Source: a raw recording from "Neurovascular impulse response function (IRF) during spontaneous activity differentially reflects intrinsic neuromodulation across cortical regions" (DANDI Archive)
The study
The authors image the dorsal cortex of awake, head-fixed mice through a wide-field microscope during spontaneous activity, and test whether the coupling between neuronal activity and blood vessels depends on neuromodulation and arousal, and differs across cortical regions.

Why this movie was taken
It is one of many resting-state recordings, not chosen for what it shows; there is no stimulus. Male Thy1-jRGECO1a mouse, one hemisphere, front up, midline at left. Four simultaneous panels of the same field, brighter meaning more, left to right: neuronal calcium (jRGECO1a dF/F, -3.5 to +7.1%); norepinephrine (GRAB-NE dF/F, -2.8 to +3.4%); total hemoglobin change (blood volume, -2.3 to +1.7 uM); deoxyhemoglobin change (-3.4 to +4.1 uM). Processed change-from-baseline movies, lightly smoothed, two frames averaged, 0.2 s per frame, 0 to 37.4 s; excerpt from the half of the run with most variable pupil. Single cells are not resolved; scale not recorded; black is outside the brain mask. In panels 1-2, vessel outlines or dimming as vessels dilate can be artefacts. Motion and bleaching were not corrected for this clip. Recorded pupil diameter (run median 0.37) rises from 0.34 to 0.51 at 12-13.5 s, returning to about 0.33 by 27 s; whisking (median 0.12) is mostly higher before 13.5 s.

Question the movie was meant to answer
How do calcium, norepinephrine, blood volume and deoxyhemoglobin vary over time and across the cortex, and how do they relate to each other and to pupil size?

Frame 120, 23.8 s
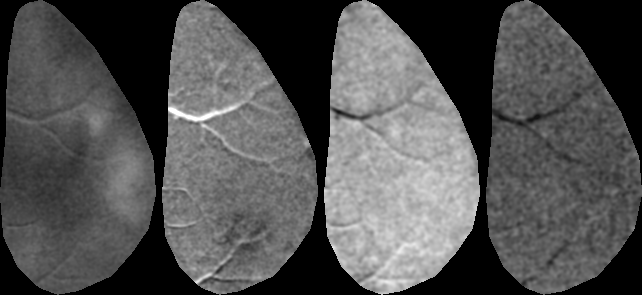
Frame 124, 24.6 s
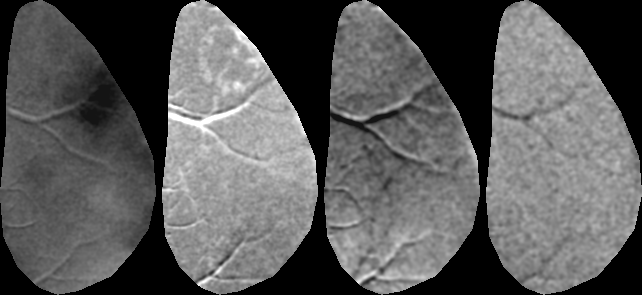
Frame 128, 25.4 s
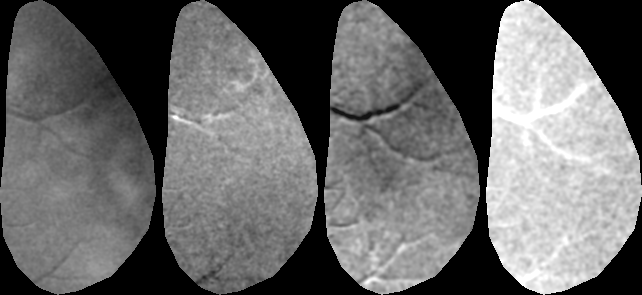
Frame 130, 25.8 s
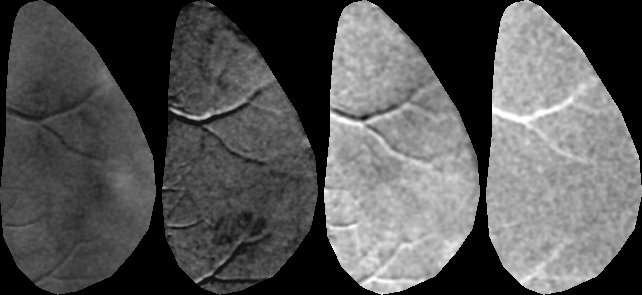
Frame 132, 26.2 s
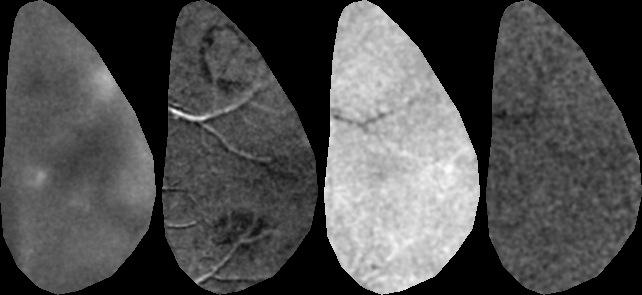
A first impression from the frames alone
The 2-3 s hemisphere-wide blood cycles may be heartbeat aliased by slow sampling rather than arterial constriction and refill. Seen: deoxyhemoglobin goes from near baseline (24.6 s) to its maximum (25.4 s), to well below baseline (26.2-26.6 s) and back to baseline (27.4 s), almost uniformly, with tissue and vein nearly in step. My notes called this arterial constriction and refill, yet it is faster than classic vasomotion (near 0.1 Hz) and shows little venous delay. Following from the background: two averaged frames per 0.2 s implies about 10 Hz raw sampling. Established: awake mouse heart rate lies around this rate, so pulsation can fold to a fraction of a hertz, and averaging two frames would not remove it. Inference: colours sampled at different cardiac phases could create the 0.5 s offset between total and deoxyhemoglobin and the late GRAB-NE steps; heart rate moving away from the sampling rate in arousal could make cycles look smallest when the pupil is wide. Breathing or real low-frequency oscillation remain possible.

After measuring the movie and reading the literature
Fast cortical blood cycles probably not heartbeat aliasing
Hemisphere-wide 2-3 second swings in blood volume and oxygenation are present in this recording, and their colour balance, timing and frequency content here and in five other recordings fit real blood-flow oscillation better than a heartbeat folded down by slow sampling, although the decisive test (ECG or a faster camera) is not available.

The tests that would settle this, an ECG, raw single-colour frames or another frame rate, were not available; the evidence below is indirect.

As arousal subsides, the imaged hemisphere goes through a short train of blood cycles. Deoxyhaemoglobin peaks at 22.8, 25.4 and 28.0 s, swinging from +2.98 to -1.54 uM; blood volume swings about 1.7 uM, oppositely and 0.4 s earlier. The change is nearly uniform, with veins almost in step with tissue. The first reader saw this correctly, though the regular train has only three peaks, and GRAB-NE mirrors blood volume at zero lag.

The proposal was that a heartbeat near 10 Hz, sampled at 10 Hz per colour, folds to a fraction of a hertz. The premise is fair: the record gives 10 Hz, and the instrument takes four short exposures per 100 ms.

Three measurements speak against it. An arterial pulse should give apparent deoxyhaemoglobin changes below 0.31-0.61 of total haemoglobin whatever the LED timing; observed ratios are 1.15-2.80 in 6 of 6 movies and 0.87 or more in 23 of 23 windows. This rests on standard optical constants and on arterial saturation. A folded pulse keeps a fixed phase angle; here the angle changes with frequency beyond constant-phase surrogates in 5 of 6 movies, and volume leads in 23 of 23 windows, with no sign flip. Reported heart rates of 7-13 Hz would spread folded power over 0-3 Hz, yet 94-98% of deoxyhaemoglobin and 87-94% of total-haemoglobin power lies below 0.6 Hz in 6 of 6 movies from four animals. Independently, a 20 Hz system that resolves the heart at 8-10 Hz still shows haemodynamic power below about 0.5 Hz.

Against my reading: the implied red-green phase of 101-118 degrees is near that of adjacent LED slots; other4 does not exclude constant phase, and other2 fits it slightly better than washout; signals above 1.2 Hz, which may contain folded pulse, also exceed the arterial colour bound, so the bound was not validated; smaller cycles at wide pupil in main match the proposal; and the vein amplitude is circular, because veins were picked by that amplitude.

I put aliasing as the main cause at about 5% and real haemodynamics at about 88%. The nearest known results are PMC10592480 and the 0.1-0.3 Hz oxygen band in PMC8282088; nothing substantial is left as new. The driver is untested: in the main movie calcium predicts the cycles no better than calcium from an unrelated recording. The source paper could not be found, so its filtering and captions remain unchecked.

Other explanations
1) Cardiac aliasing (the finding), about 5%. FOR: 10 Hz per colour confirmed; four sequential LED frames per 100 ms, 2-8 ms exposures in the group's instrument paper, so folding is possible; two-frame averaging would not remove it; implied 625-vs-525 phase 101-118 deg in 6 of 6 movies, near the 90 deg of adjacent slots; lateral-to-medial lag could be a time-stretched pulse wave; smaller cycles at wide pupil in main (r -0.46), as the finding predicted. AGAINST: (a)-(e). Pupil does not relate consistently to cycle frequency (r 0.13, -0.40, 0.54, -0.28, -0.29). Positive control inconclusive: above 1.2 Hz, sd is 10-15% (HbR) and 18-30% (HbT) of the low band and HbR/HbT is lower than the low band in 6 of 6, but at 0.65-1.89 it still exceeds the arterial bound, so either that band is not mainly cardiac or the bound is too tight.
2) Breathing folded directly, about 1%: 2.5 Hz is sampled properly at 10 Hz; near 5 Hz two-frame averaging attenuates about tenfold (inference). Breathing-rate modulation remains a possible driver.
3) Local neuronal drive: Ca-to-HbR minimum r is -0.46 in main, inside the mismatched-movie null (5th percentile -0.51); 5 of 5 others are beyond it, -0.54 to -0.84, but only 3 (-0.73, -0.74, -0.84) beyond the null's extreme of -0.62.
4) Motion, about 3%: vessel edges do jump (frames 129-130); alone it would not give uniform opposite HbT and HbR (inference).
5) GRAB-NE mirror: residual haemoglobin absorption or real NE effect, unresolved. NE-HbT correlation r is -0.81, -0.69, -0.91, -0.96, -0.46 in five NE movies; the acetylcholine movie peaks at +0.64 at 1.0 s lag, zero-lag +0.36.

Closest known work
PMC10592480 (opened), nearest: awake mouse wide-field jRGECO1a plus haemodynamics at 20 Hz; haemodynamic power cut off below about 0.5 Hz, breathing 1-4 Hz, heart 8-10 Hz; low-passed at 0.25 Hz. Same signals, heart not folded; no analysis of 2-3 s HbT/HbR cycles in the passages read.
PMC8282088 (opened): awake mouse cortical oxygen has a 0.1-0.3 Hz band-limited component near vasomotion frequency, flat spectrum post-mortem. Same kind of oscillation, electrodes, slightly slower.
PMC6893036 (opened): heart rate 7-13 Hz in the optical signal of head-fixed mice; respiration modulates oxygenation. No aliasing test.
PMC6230988 (opened): respiration aliasing in rat fMRI shown by changing sampling rate. Same logic, other modality.
PMC5003860 (opened): wide-field methods; low-pass filtering recommended against heart and breathing noise.
PMC11177117 (opened): the instrument.
Mouse Mayer-wave imaging is a lead from memory; searches did not find it and PMC5206542 was unavailable.
Left as new: only a negative check of aliasing in this dataset, and a six-second fast train in one movie.

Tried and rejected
Pupil vs instantaneous frequency: inconsistent sign. Spectrograms: no clear sweeping line; other6 GRAB-NE has an unexplained 1.88 Hz peak (5.35% of power). Venous delay: 0.02-0.05 s, and a folded pulse wave could mimic it. Vessel amplitudes: HbR 1.22-1.39 in 'veins', but those pixels were selected by HbR amplitude, so that number is circular; HbR in HbT-rich non-vein pixels is 1.00-1.03 vs tissue 0.98-0.99, while HbT there is only 1.15-1.22, so the contrast is weak and is not used as evidence. Fixed phase angle (101-118 deg) does not separate models. 625-on-525 slope (-0.36 to -0.82 vs +0.20) depends on phase, so the amplitude bound was preferred. High-band colour control inconclusive.
PROCESSING: the movies are already processed change-from-baseline, smoothed 1.5 px, two frames averaged. Averaging cannot create a 0.4 Hz cycle from a sub-5 Hz signal except weakly near 5 Hz, and cannot remove a folded 10 Hz pulse; HbT and HbR share two measured colours, so unmixing can correlate them, and sequential exposure could offset them by tens of ms, not directly by 0.4 s. Mask averaging could hide local differences, but pixel correlations are 0.91-0.98. The excerpt was chosen from the high-pupil-variance half and is 37 s, so frequency drift over a run is untested.

